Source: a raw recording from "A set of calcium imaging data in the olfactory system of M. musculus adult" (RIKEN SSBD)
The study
In vivo two-photon GCaMP imaging of sensory neuron cell bodies, their axon terminals in olfactory bulb glomeruli, and mitral/tufted cells, comparing activity during nasal airflow (natural breathing, artificial sniffing or continuous flow) and during odors at several dilutions.

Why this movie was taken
It is one trial of a series on mechanosensory (airflow) responses, not chosen for what it shows. It films olfactory sensory neuron cell bodies in the epithelium of a living mouse; the site and an unnamed odor are inferred from the folder name 'OE_odor'. GCaMP (variant not recorded) brightens when calcium rises. Artificial sniffing is inferred at one cycle per 0.6 s. Stimulus times are not recorded; odor onset near 49 s is only inferred from signal timing in sampled trials of the series. Both panels show the same 509 x 24 µm strip, 0.66 µm per pixel. Top: fluorescence, lightly smoothed. Bottom: dF/F against the 42-47 s mean, blurred: black no change, red +18%, yellow +48%, white +90% or more, blue -15%, cyan -30%. Frames are 0.106 s apart, each the mean of 3 scans, covering 30.0-59.8 s of a 60 s recording. Detector offset is not subtracted, and motion and bleaching are uncorrected; airflow may move the tissue.

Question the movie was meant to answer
Does the fluorescence of the cell bodies change during artificial sniffing and around the probable odor time, and if so where, when and in which direction?

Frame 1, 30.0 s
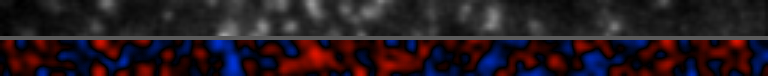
Olfactory sensory neurons, each generally expressing one odorant receptor, lie packed in the nasal epithelium, with a dendrite bearing cilia in the mucus and an axon running to a glomerulus in the bulb. From other work, odor binding activates Golf and adenylyl cyclase III, and cAMP opens cyclic-nucleotide-gated channels, with calcium-activated chloride current adding depolarization. Spiking then admits calcium through voltage-gated channels in the soma, which GCaMP should report here. Some of these neurons also respond to pressure, apparently through the same cAMP cascade, so airflow alone could excite them. The trial asks whether these cell bodies follow the sniff cycle, and how they respond when odor probably arrives near 49 s.

At this moment the neurons show no coordinated response. Scattered somata stand out as rounded spots, most densely in the middle of the strip, against dimmer tissue; their brightness could reflect resting calcium, GCaMP expression or depth. Relative to the later baseline, weak rises and dips lie side by side, often without matching individual somata. A broader rise among the central cells and a dip beside a bright soma are probably noise, slight tissue displacement or slow drift, though spontaneous activity cannot be excluded from one frame.

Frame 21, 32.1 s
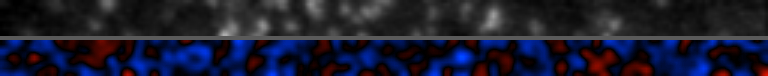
The neurons still show no sustained calcium response, but the tissue as a whole is moving to a beat. The same somata keep their places and roughly their brightness, and the broad central rise at 30.0 s was gone by 30.3 s. Similar small rises return near 30.6, 31.2 and 31.8 s, each followed within about 0.3 s by a fall of 2-4 percentage points, as at 32.1 s, in dim tissue as well as over cell bodies. That spacing matches the presumed 0.6 s sniff. Somatic GCaMP signals usually take several hundred milliseconds or more to decay, so such quick, widespread reversals fit a slight airflow-driven shift of the epithelium better than spiking in individual neurons, though two seconds is a short record.

The bright soma right of the central group tends to go the other way, dimming when its surroundings brighten, most clearly at 30.6 and 31.8 s. Opposite signs in neighbouring places are expected if the tissue shifts slightly through the focal plane. The dip beside the bright soma left of the group, which also recurs at 31.8 s, fits the same explanation; lower local calcium than in the later baseline remains possible.

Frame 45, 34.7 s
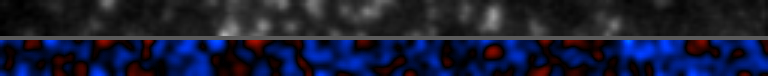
The neurons still show no lasting calcium response, while the strip as a whole keeps rising and falling with the presumed sniff. Fluorescence is near baseline at 33.8 s, about 2.5% below it at 34.0 s, 2% above at 34.2 s and 3% below at 34.7 s, in dim tissue as well as over the central somata. Rises have now recurred about every 0.6 s for more than four seconds, so a common rhythm is clear. That airflow drives it is an inference, because the airflow itself is not recorded.

Tissue movement is the likelier cause. The bright soma right of the central group dips while its surroundings rise at 34.2 s, then rises while they dip at 34.7 s, and it does so repeatedly, with no visible lag. A cell lying on the other side of best focus from its neighbours would behave that way when the epithelium moves in depth, whereas a calcium signal would have to rise in one cell and fall in the next at the same instant. Small mechanosensory calcium signals could still be hidden beneath, but no soma brightens persistently.

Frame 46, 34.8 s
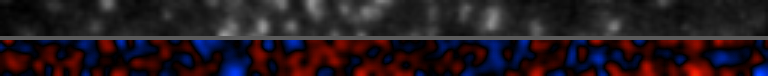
The tissue reverses as a whole within one frame: fluorescence goes from about 3% below baseline to 1% above it, in dim stretches without distinct somata as well as among the central cells. No neuron stands out as newly active. This rise comes about 0.6 s after the one at 34.2 s, and those at 30.0 and 31.8 s also lie close to whole presumed cycles earlier. The step is small in any one place, but averaged over the strip it is several times the remaining scatter, so it belongs to the regular rhythm and is not a chance fluctuation. The link to airflow is still inferred.

The bright soma right of the central group again opposes its surroundings, dipping now after rising at 34.7 s, and the dip beside the bright soma left of the group returns. A reversal completed in about 0.1 s, with opposite signs in different cells, fits the epithelium shifting with each airflow pulse, probably partly in depth, better than cell-by-cell spiking. A small calcium rise shared by cells and out-of-focus processes could add to it, but this single reversal cannot separate the two.

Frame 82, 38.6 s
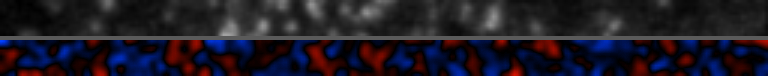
The neurons still show no lasting calcium response: the same somata keep their places and brightness, and no cell stays above baseline. The tissue as a whole continues to rise and fall about every 0.6 s through this stretch, for example up at 35.4 and 36.7 s, and among the central cells again just before 38.5 s, with a fall between one rise and the next. By 38.6 s it has slipped back to about baseline on the falling side of a cycle, with no slow decline underneath: averaged over whole cycles the strip stays within about 1% of the same level.

The steadiness of the beat says something about its source. The cells that brighten with the dim tissue, including one small soma left of the central group and an elongated one at the group's left side, do so every cycle, while the bright soma right of the group and the one at its far left dim every cycle. The image also shifts by roughly 0.2 µm across the strip's short axis at the same rhythm. This favours slight movement of the epithelium with each airflow pulse over mechanosensory calcium, although a small shared calcium signal could ride on it. Brief local rises elsewhere fade within a fraction of a second, giving no evidence of sustained firing.

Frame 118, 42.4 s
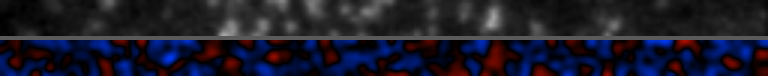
The neurons still show no sustained calcium response, and the sniff-paced rhythm of the whole tissue carries on unchanged. The strip rises and falls by roughly 2% either way in each 0.6 s cycle. By 41.8-42.4 s most of it is below baseline, dim tissue included, because these moments fall in the low half of the cycle, as 34.7 s did. The bright soma right of the central group again stands above baseline while its surroundings dip. This repeated opposition favours displacement over calcium in that cell, though the airflow is unrecorded.

There is no sign of a slow change that would point to tonic activation by airflow: averaged over whole cycles, the strip stays within about half a percent of its later baseline, and the dim tissue between the bright soma and the central group is no lower than it was in the preceding ten seconds. The rhythm was already present when this record began, so a steady airflow effect established earlier would be invisible here. The tissue is now inside the baseline period, so its present dip shows how much that reference itself fluctuates.

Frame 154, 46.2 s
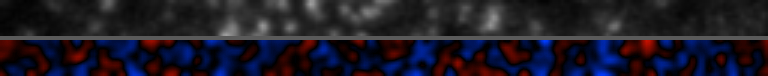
The sensory neurons remain at rest, with no lasting calcium response in any soma. The tissue completes about six more 0.6 s cycles, each with a rise and a fall of around 2%. The low at 42.4 s, the high at 45.0-45.6 s and the weaker level at 46.2 s are different points of the same repeating cycle and do not mark a slow climb: 46.2 s catches the tissue just as it begins its rise. Dim stretches and the central somata take part together while the cells keep their places.

The bright soma right of the central group is about 5% above baseline at 43.0-44.3 s, in the low and turning part of the cycle, and about 5% below it at 46.2 s, so it keeps its opposite phase. One steady phase relation in each cell, cycle after cycle, fits a small mechanical shift at every sniff better than irregular spontaneous firing.

All these moments help define the baseline. An odor response must stand clear of this rhythm, which reaches about 5-7% in the most affected somata, and must outlast a single cycle.

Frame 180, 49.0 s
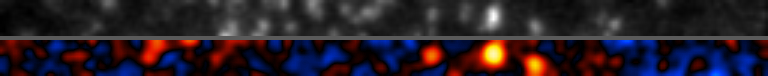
A few sensory neurons abruptly take up calcium between 48.7 and 49.0 s, the first clear response in this trial. The bright soma right of the central group and a dimmer soma farther right start together near 48.8 s; by 49.0 s they reach roughly 60-80% and 40-50% above baseline. The soma closer to the group follows about 0.1 s later, reaching about 30%. A patch far left of the group has been rising since about 48.7 s to 20%; it matches no distinct soma and is less certain.

These rises fill whole cell bodies, far exceed the sniff rhythm and do not reverse with it, while most central somata stay near baseline, so tissue movement is an unlikely cause. Separated neurons rising together point to a shared stimulus, probably the odor, given the inferred onset, with only cells carrying suitable receptors firing and admitting calcium. In three companion trials the same cells rise at the same time, which argues against chance spontaneous firing. Preceding sniffs evoked nothing comparable, but a pressure change at odor delivery cannot be excluded.

The soma nearest the group had already crept about 5-7% above baseline from 46.8 s. Weak spontaneous activity is possible, but so is a small shift; the tissue-wide highs and lows before onset are the sniff rhythm.

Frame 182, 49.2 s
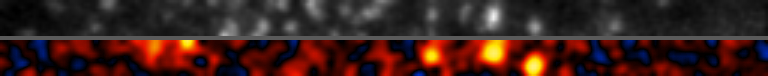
The responding neurons extend their calcium rise, so voltage-gated entry, probably driven by odor-evoked spiking, still exceeds clearance. The soma nearest the central group, almost steady to 49.1 s, climbs from about 30% to 45-50% above baseline by 49.2 s, and the one farthest right goes from about 40% to 60%. The bright soma reaches about 75% at 49.1 s, then drops to about 60% at 49.2 s. That drop need not mean calcium is falling: this cell has dimmed at every sniff-paced rise of the tissue, and the tissue is rising now.

Between 49.1 and 49.2 s much of the strip brightens, dim stretches included, close to 24 assumed cycles after the abrupt rise at 34.8 s, so the airflow-paced movement continues beneath the odor response. It is unlikely to explain the gain in the soma nearest the group, which did not follow that rhythm before the odor.

Far left, a spot at the strip's edge dips, then jumps to about 45%. Without a distinct soma there, a responding cell only partly in the plane is possible, but not established. Differences among the cells could reflect receptor sensitivity, odor access or resting calcium.

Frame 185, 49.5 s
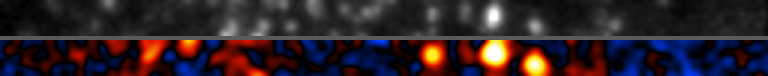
The three clearest responders keep building their calcium signal while the surrounding tissue falls, separating neuronal activity from the tissue-wide rhythm. The bright soma climbs from roughly 60% to about 90% above baseline; part of that regain is its usual opposite swing to the tissue, but it passes its level at 49.1 s, so calcium is still accumulating there, or GCaMP is still catching up with earlier entry. The soma farther right climbs from about 60% to nearly 80%. The one nearest the central group dips at 49.3 s and then passes 50%, a small net gain.

By 49.5 s much of the strip, most evenly at the far right, drops below baseline, about half a presumed sniff after the widespread rise at 49.2 s. That fits the airflow-paced movement and cannot explain the responders' opposite course, least of all in the two that were not locked to it before.

Far left, the edge spot and the patch beside it flicker but stay raised by about 30% through this fall, making a partly imaged or out-of-focus responding cell more likely. Most central somata remain near baseline, consistent with receptor-selective odor activation.

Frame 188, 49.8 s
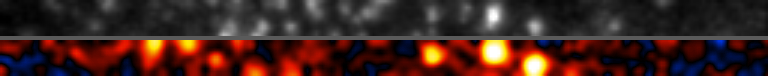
The responding neurons keep their calcium high through another presumed sniff, and the response is spreading to weaker sites. The soma farthest right among the responders climbs from nearly 80% to the 90% ceiling of the scale, so entry there still outpaces clearance, or GCaMP is still catching up. The one nearest the central group continues upward to about 70% at 49.7 s, then drops back to about 55% as the tissue rises again at 49.8 s. The bright soma is already at the ceiling, so further gain cannot be judged from its centre.

Far left, the patch strengthens from about 30% to 40%, and the edge spot recovers to about 45% after a dip at 49.6 s. Their persistence makes odor-activated cells partly in the plane, or out-of-focus processes, more likely. Weaker rises of 20-35% near the left-central somata develop from 49.6 s, but do not cleanly match cell bodies.

At 49.8 s much of the dim tissue rises too, one presumed cycle after 49.2 s. This movement probably adds to the weaker rises, though those began before the widespread one and lie where the neighbouring tissue changes far less, so later calcium entry in other cells is the likelier main cause.

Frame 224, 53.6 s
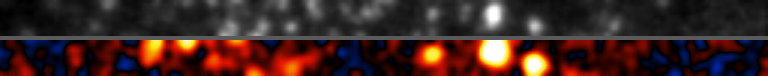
The odor-responsive neurons sustain their calcium for several presumed sniffs, and a slower group joins them before some begin to recover. The soma nearest the central group reaches about 75-80% above baseline at 50.5-52 s, then eases back to about 55% by 53.6 s. The responder farthest right stays above the 90% ceiling at its centre, but its saturated core is largest near 51.5 s and has shrunk by more than half by 53.6 s. The bright soma's core is largest at about the same time and then shrinks a little, so it too may be past its peak although its centre is hidden by the ceiling.

At the upper edge of the strip among the left-central cells, a site climbs from about 25% to 60% by 51.7 s, then falls to roughly 40%; one at the lower edge peaks slightly later. A small soma nearby reaches only 30-40% and has not turned down. These sites reach half their rise 0.3-0.9 s after the first responders, and the far right stays near baseline, so this looks like calcium in additional, partly imaged or out-of-focus cells.

The later recruits may have less sensitive receptors or slower odor access. The declines could reflect adaptation, which in these neurons includes calcium-calmodulin feedback on the cAMP-gated channels (PMC7198493), or falling odor concentration; odor offset is unrecorded.

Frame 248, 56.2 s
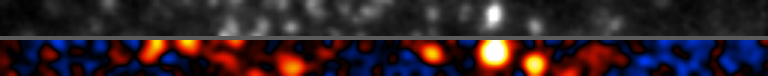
The odor-responsive neurons are clearing calcium faster than it enters, though none has returned to rest. The responder farthest right loses its saturated core and falls unevenly to roughly 65% above baseline by 56.2 s, while the soma nearest the central group slips from about 55% to 40%, with a brief rebound at 54.9 s. The bright soma remains beyond the scale's ceiling at its centre, but its saturated area shrinks by about a quarter, so it is probably declining as well. Decline over seconds suggests weakening drive, through adaptation or falling odor, with GCaMP and calcium clearance setting part of the pace.

The left-central edge sites ease too, but the small soma there does not: it holds an average near 35% and swings about that level every 0.6 s, reaching about 50% at 55.8 s. A patch beside it and the dim tissue at the far right swing in the same phase. The small soma swung in this phase before the odor as well, and relative to its own brightness the swing has hardly changed. Airflow-paced movement of a brighter cell therefore accounts for it without sniff-by-sniff calcium entry, although a small rhythmic calcium signal remains possible.

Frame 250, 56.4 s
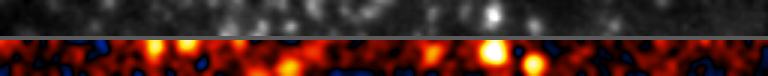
The tissue as a whole jumps upward on top of the odor response, mostly in one frame. At 56.3 s the dim tissue is still mixed, but by 56.4 s most of the strip, including the far right with few distinct somata, is slightly above baseline. This falls 12 presumed 0.6 s sniffs after the rise at 49.2 s and 36 after that at 34.8 s, so the rhythm has kept its timing right through the odor response. Because it was the same before odor, airflow-driven movement is the likelier cause, though a small shared mechanosensory calcium signal remains possible.

The edge sites far left, the small left-central soma and the patch beside it brighten too, probably through this movement rather than renewed odor drive. The bright soma does the opposite, as it did at rest: its saturated core shrinks by more than a third in one frame, too fast for calcium clearance and best explained by displacement. The responder farthest right gains a little, and the one nearest the central group weakens by 56.3 s and barely recovers; clearance or displacement could explain these smaller differences.

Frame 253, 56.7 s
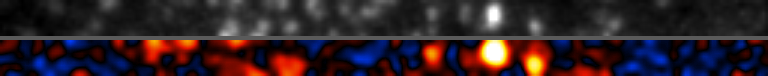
The tissue-wide rise reverses within about half a presumed sniff, leaving the odor response exposed as the slower signal. Fluorescence eases through 56.5-56.6 s and lies mostly below baseline by 56.7 s, from dim tissue far left to the far right, much as it fell between 49.2 and 49.5 s. This again fits airflow-paced movement, although a small shared calcium signal cannot be excluded.

The left-central sites fall with it, but further: the edge sites far left drop from about 55% to 25-30% above baseline, and the small soma from about 45% to 25%. Cells only partly in the plane would be especially sensitive to displacement, though rapid calcium clearance between sniff-timed entries could contribute.

The main responders keep their calcium better. The bright soma stays saturated, and its core enlarges again as the tissue falls, the reverse of its shrinkage at 56.4 s. The one nearest the central group ends near 35%. The one farthest right weakens from about 70% to 60%; ongoing clearance and the same small movement probably both contribute.

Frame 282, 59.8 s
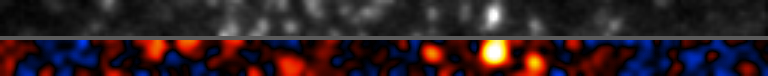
The odor-responsive neurons are still clearing calcium slowly when the recording ends, and none of the three main responders has returned to rest. The responder farthest right eases unevenly from roughly 60% to 40% above baseline, and the soma nearest the central group from about 35% to 25-30%. The bright soma stays near the scale's ceiling at its centre, but its saturated core shrinks by more than half, so it too is declining. Adaptation, fading odor and slow calcium or GCaMP recovery cannot be separated.

The tissue still rises and falls with each presumed sniff: broadly up at 58.2 s, 15 cycles after 49.2 s, and low at 59.3 s. The small left-central soma follows, near 50% at 58.2 s, below 20% at 59.3 s and back near 45% one frame later, while the bright soma and the one nearest the group dip as it peaks at 58.2 s. Jumps of that size within 0.1 s, with opposite signs in different cells, favor movement of the epithelium over sniff-timed calcium entry, which remains possible as a smaller part.

Overall, selected neurons show a sustained, probably odor-evoked rise; the sniff rhythm is clear in the tissue, but a mechanosensory calcium response remains unproven.

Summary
Olfactory sensory neurons detect odor with receptors on their cilia. In other work, cAMP-gated channels depolarize the cell, and spiking then admits calcium into the soma, where GCaMP reports it. From 30.0 to 48.6 s no soma showed a clear, lasting calcium rise; at most, one crept up 5-7% from 46.8 s. Instead the whole strip rose and fell by about 2% every 0.6 s, the presumed sniff. Dim tissue and some somata brightened together, while others dimmed at the same instant, which points to airflow-driven movement of the epithelium.

Between 48.7 and 49.0 s, three separated neurons abruptly took up calcium, probably because odor reached suitable receptors, while most central somata stayed near baseline. Two passed 90% above baseline, the display ceiling, within a second; the third reached 75-80% by about 51 s. Left-central sites, probably including partly imaged cells, joined more slowly, and several peaked near 52 s. By 59.8 s two main responders had fallen to about 40% and 25-30%. The strongest was still near the ceiling, but its saturated area had shrunk to about a quarter of its maximum, so it was declining too. Adaptation, fading odor and slow calcium or GCaMP recovery could all contribute.

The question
The movie answers partly. Around the probable odor time the answer is clear: fluorescence rises in selected somata between 48.7 and 49.0 s, in three cells right of the central group and more slowly at left-central sites, and persists to 59.8 s (compare 38.6 with 49.2, 53.6 and 59.8 s). No soma shows a convincing sustained decrease. Three companion trials of the same field repeat the response in the same cells at the same time. That odor caused it is probable, since its timing is unrecorded.

During sniffing, fluorescence does change with a regular 0.6 s rhythm (up at 34.8, 49.2, 56.4 s; down at 34.7, 49.5, 56.7 s), present in every cycle before the odor and explaining about three quarters of the variation in the strip's mean. Its direction differs between cells, and a shift of about 0.2 µm accompanies it, so movement is the likelier cause. Mechanosensory calcium is unproven, not excluded: airflow is unrecorded, movement is uncorrected, and there is no airflow-free period, so a steady effect of airflow would be hidden in the baseline.

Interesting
1. Recruitment is staggered: two neurons start near 48.8 s and a third about 0.1 s later, while left-central sites reach half their rise 0.3-0.9 s after these. Receptor sensitivity or odor access could differ. I am confident of the delay, less of its cellular source. Volumetric imaging across concentrations, with measured odor arrival, would test this.

2. Recovery differs: one responder falls to about a third of its peak, while a small left-central soma hardly declines by 59 s and the strongest stays near the display ceiling. Adaptation, receptor affinity or GCaMP saturation could differ. The difference is clear, but its cause is not. Raw, offset-corrected traces, timed odor offset and repeated pulses would help.

3. Cells keep opposite signs of the sniff rhythm: the small left-central soma brightens when the bright soma right of the group dims, cycle after cycle and in the companion trials. The small soma's swing grows during odor only about as much as the cell itself brightens. Movement in depth explains this best, with moderate to high confidence. The soma nearest the central group gains a weak rhythm only after odor, where sniff-timed calcium entry or movement are both possible. A calcium-insensitive reference fluorophore, recorded airflow and an airflow-free period would separate them; blocking cAMP-gated channels would then test for transduction.

